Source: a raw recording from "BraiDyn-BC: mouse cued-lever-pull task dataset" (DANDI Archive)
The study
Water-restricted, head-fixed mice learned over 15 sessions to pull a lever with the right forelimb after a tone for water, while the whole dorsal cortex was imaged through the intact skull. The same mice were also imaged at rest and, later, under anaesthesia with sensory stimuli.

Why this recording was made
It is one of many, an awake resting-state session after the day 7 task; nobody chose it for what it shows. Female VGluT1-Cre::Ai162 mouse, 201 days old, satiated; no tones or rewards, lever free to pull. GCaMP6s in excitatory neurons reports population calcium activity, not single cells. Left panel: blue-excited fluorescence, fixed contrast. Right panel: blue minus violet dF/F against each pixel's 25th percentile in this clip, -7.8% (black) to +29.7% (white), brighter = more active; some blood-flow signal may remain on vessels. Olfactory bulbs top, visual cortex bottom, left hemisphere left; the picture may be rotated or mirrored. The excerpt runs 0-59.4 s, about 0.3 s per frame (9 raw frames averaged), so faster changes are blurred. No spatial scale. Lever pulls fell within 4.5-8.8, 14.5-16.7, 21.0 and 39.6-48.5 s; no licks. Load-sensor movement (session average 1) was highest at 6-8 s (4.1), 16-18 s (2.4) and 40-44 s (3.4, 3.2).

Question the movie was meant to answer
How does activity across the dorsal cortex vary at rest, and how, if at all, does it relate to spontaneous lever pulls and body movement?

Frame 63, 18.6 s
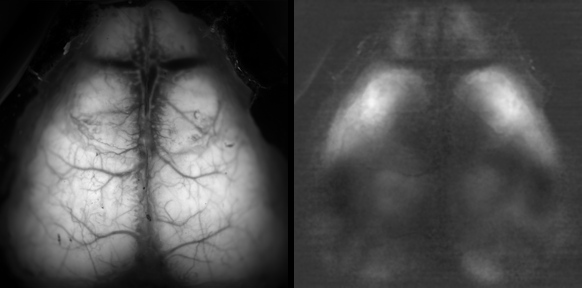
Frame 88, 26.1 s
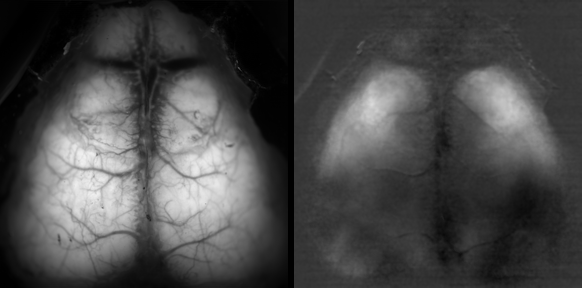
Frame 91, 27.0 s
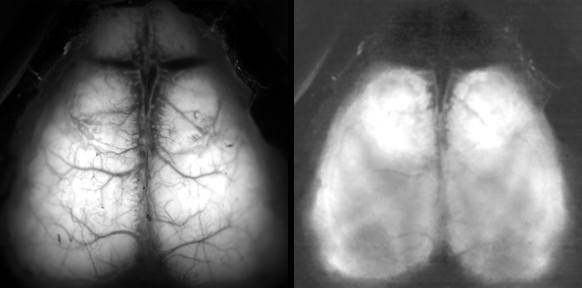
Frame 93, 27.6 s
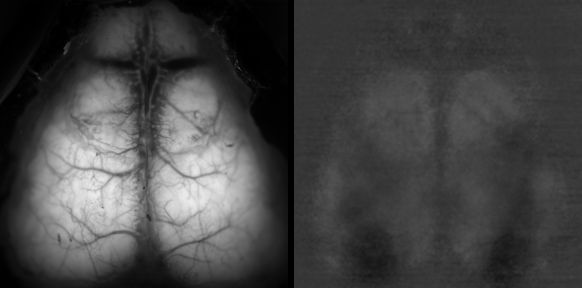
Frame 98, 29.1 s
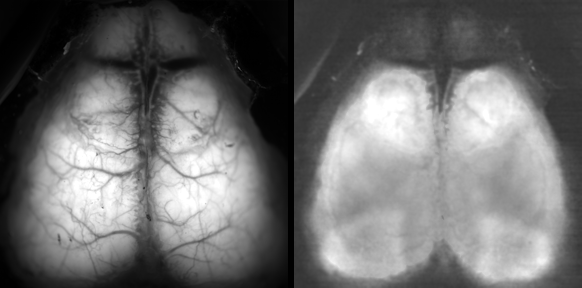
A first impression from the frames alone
Successive bilateral events fall on a beat of about 2.1 s even though different areas take part. Frames and timed notes: bilateral events fall at 18.6 s (crescents), 20.7 s (most cortex), 24.9 s (visual, medial frontal and retrosplenial), 27.0 and 29.1 s (global, frontal-weighted), 31.2-31.5 s (weak posterolateral, then medial and retrosplenial), 33.3 s (global, posterolateral-weighted) and 35.4 s (limb and anterolateral). From 24.9 to 35.4 s each step is 2.1 s within one sample. The 31.2 s beat is weak, and 22.8 s is quiet. A looser spacing of about 1.5-2.1 s returns at 52.5, 54.6, 56.1-56.4 and 58.2 s. Inference: a shared slow excitability cycle of about 0.5 Hz may set when cortex can fire, while the areas recruited vary from beat to beat. Slow up/down-like alternation in a drowsy animal is one possibility. The summary treats the three large events as separate and does not mention a beat. Caveat: I chose these events after the fact, other peaks (20.1, 26.1 s) lie off the beat, and sampling is 0.3 s.

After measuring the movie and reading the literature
Two-second bursts at rest, but no proven clock
In one resting mouse, six bursts of activity in both hemispheres came about two seconds apart while it sat still, each in a different mix of areas, but their spacing was no more even than matched random signals give and no significant beat appeared in five other one-minute clips.

The strongest measurement against a shared clock comes first. The five intervals of the claimed run are no more even than those of phase-randomised (p=0.65), IAAFT (p=0.69) or interval-shuffled (p=0.24) versions of the same clip. This is the refutation test the first reader named, although the first two nulls keep the clip's 0.47 Hz power and are strict. The full session at 30 Hz, pupil, breathing and LFP could not be tested.

What is seen is real. While this mouse sat still between lever pulls, its dorsal cortex produced six bilateral calcium events from 24.9 to 35.9 s: posterior and medial, then nearly the whole cortex twice, then a faint medial event, another large event, and a broader limb and anterolateral one. Centroids are 2.0, 2.1, 2.3, 2.0 and 2.5 s apart, and maps differ (pairwise r -0.42 to 0.61). Blue fluorescence alone shows them, shifts are below 0.3 px, and the inferred violet signal follows with opposite sign after 0.6-0.9 s.

Evidence for a beat is the onset comb: a 0.469 Hz peak, pulse-shuffle p<0.001 on amplitude but about 0.05 on ranks, and a window-maximum p of 0.003. But no phase is kept outside the run, anterolateral crescents at 20.1 and 26.1 s fall off it, and 0 of 5 other clips, including two task clips of this mouse and two other resting mice, show a significant 2.1 s beat. A loose rhythm could be missed: planted trains with 0.4 s jitter are recovered only 23% of the time.

Could processing have made it? The right panel's fixed per-pixel baseline cannot set timing. Averaging to 0.3 s rounds intervals to that step, which flatters evenness, and passes little of any faster rhythm that would alias to 0.47 Hz (12-16%). Choosing one minute of ten, and these events after seeing them, favours finding a run.

I had expected recovery after large events to set the spacing. Troughs do follow 3 of 3 large beats, yet event size does not predict the next interval (rho 0.02), and deeper troughs preceded shorter intervals (rho 0.53, p=0.04). Cause is therefore untested.

Slow alternation of active and silent cortex is known in resting wakefulness, in distinct motifs near awakening, and head-fixed mice often sleep unnoticed. The brief tall events, 3 here, 15 in another resting mouse and 5 in this mouse's day 1 task clip, resemble aberrant GCaMP6 events, though the authors report none. I score this as ordinary slow activity with a fairly even stretch.

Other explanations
1. True ~0.5 Hz cortex-wide excitability cycle gating different areas, about 8%. For: 2.1 s lag in 5 of 5 regions with different maps, survives leave-one-out, comb tests. Against: six beats, off-beat events, interval tests not significant, 0 of 5 clips.
2. Recovery after each large event sets the spacing, about 10%. For: 3 of 3 large events are followed by deep troughs. Against: size and trough tests; in 16130764 the average of 13 brief events falls only to -0.3%. Troughs below the 25th percentile follow 21 of 22 brief tall events in three clips, but I did not compare this with random moments.
3. Brief aberrant (interictal-like) events of GCaMP6 mice for the 3 large beats, about 12%. For: prominence 24-27%, width 0.5-0.7 s; 15 such events in 16130764 and 5 in 16130855; PMC5604087 describes >10% dF/F, brief, nearly always bilateral events with a refractory period. Against: the authors state none were seen; maps here vary where that paper's are stereotyped; 0.3 s averaging and no LFP; does not explain the weak beats.
4. Motion, illumination, blood flow or processing artefact, about 2%. The events themselves are not. A 2.86 or 3.80 Hz signal would alias to 0.47 Hz after averaging, but is cut to 16% or 12%, and map-varying ~20% events are not a plausible alias.
Movement, licks or pulls as pacemaker: none recorded in the run; breathing and whisking untested.

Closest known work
Nearest: PMC5401891 (opened, passages read): global slow-wave events in mouse cortex fall into distinct spatial motifs from deep anaesthesia toward awakening; its introduction cites slow waves in resting wakefulness. Same: successive cortex-wide events with varying maps. Differs: voltage indicator, anaesthesia to awakening, mean event rate 2.35 Hz. Left as new: only one fairly even ~2 s run of six GCaMP6s events, which does not pass interval tests.
PMC5648115 (opened, passages read): awake and anaesthetised transcranial GCaMP6, 0.4-4 Hz connectivity and spectra; not timing of single events.
PMC7758068 (opened, passages read): head-fixed mice often sleep with eyes open, contaminating 'rest'. Makes drowsiness plausible.
PMC5604087 (opened, passages read): aberrant brief events with 'characteristic periodic spacing', 0.1-0.5 Hz; stereotyped, mostly anterolateral, other genotypes.
Not opened, abstract openings only: PMC10015011, wave patterns across waking; PMC7900541, slow-oscillation frequencies 0.1-4 Hz; PMC4686423, rhythmic slow waves in drowsiness; PMC10592480, cortex-wide dynamics in awake mice.

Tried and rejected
A clip-wide beat: no periodicity in 0-22.5 or 37.5-59.4 s. The looser late beat at 52.5-58.2 s: section lag 1.8 s, p=0.44 linear, 0.28 square root. Unusually even intervals: p=0.65, 0.69 and 0.24 against three nulls. A preferred 2.1 s interval across animals: excess of 1.8-2.4 s intervals only in the main clip (8 of 15, p=0.009). Recovery as pacemaker: size and trough tests do not support it. Motion, saturation, blood-flow and duplicate-frame artefacts for the events: rejected. Three big peaks alone making the lag: dropping any one beat keeps 2.1 s, and clipping onsets at the 85th percentile leaves a weaker 2.1 s lag (comb 0.16); I did not drop all three together except by masking the core, which removed the lag. Olfactory bulb as pacemaker: no matching beat from 24.9 to 33.3 s by eye.

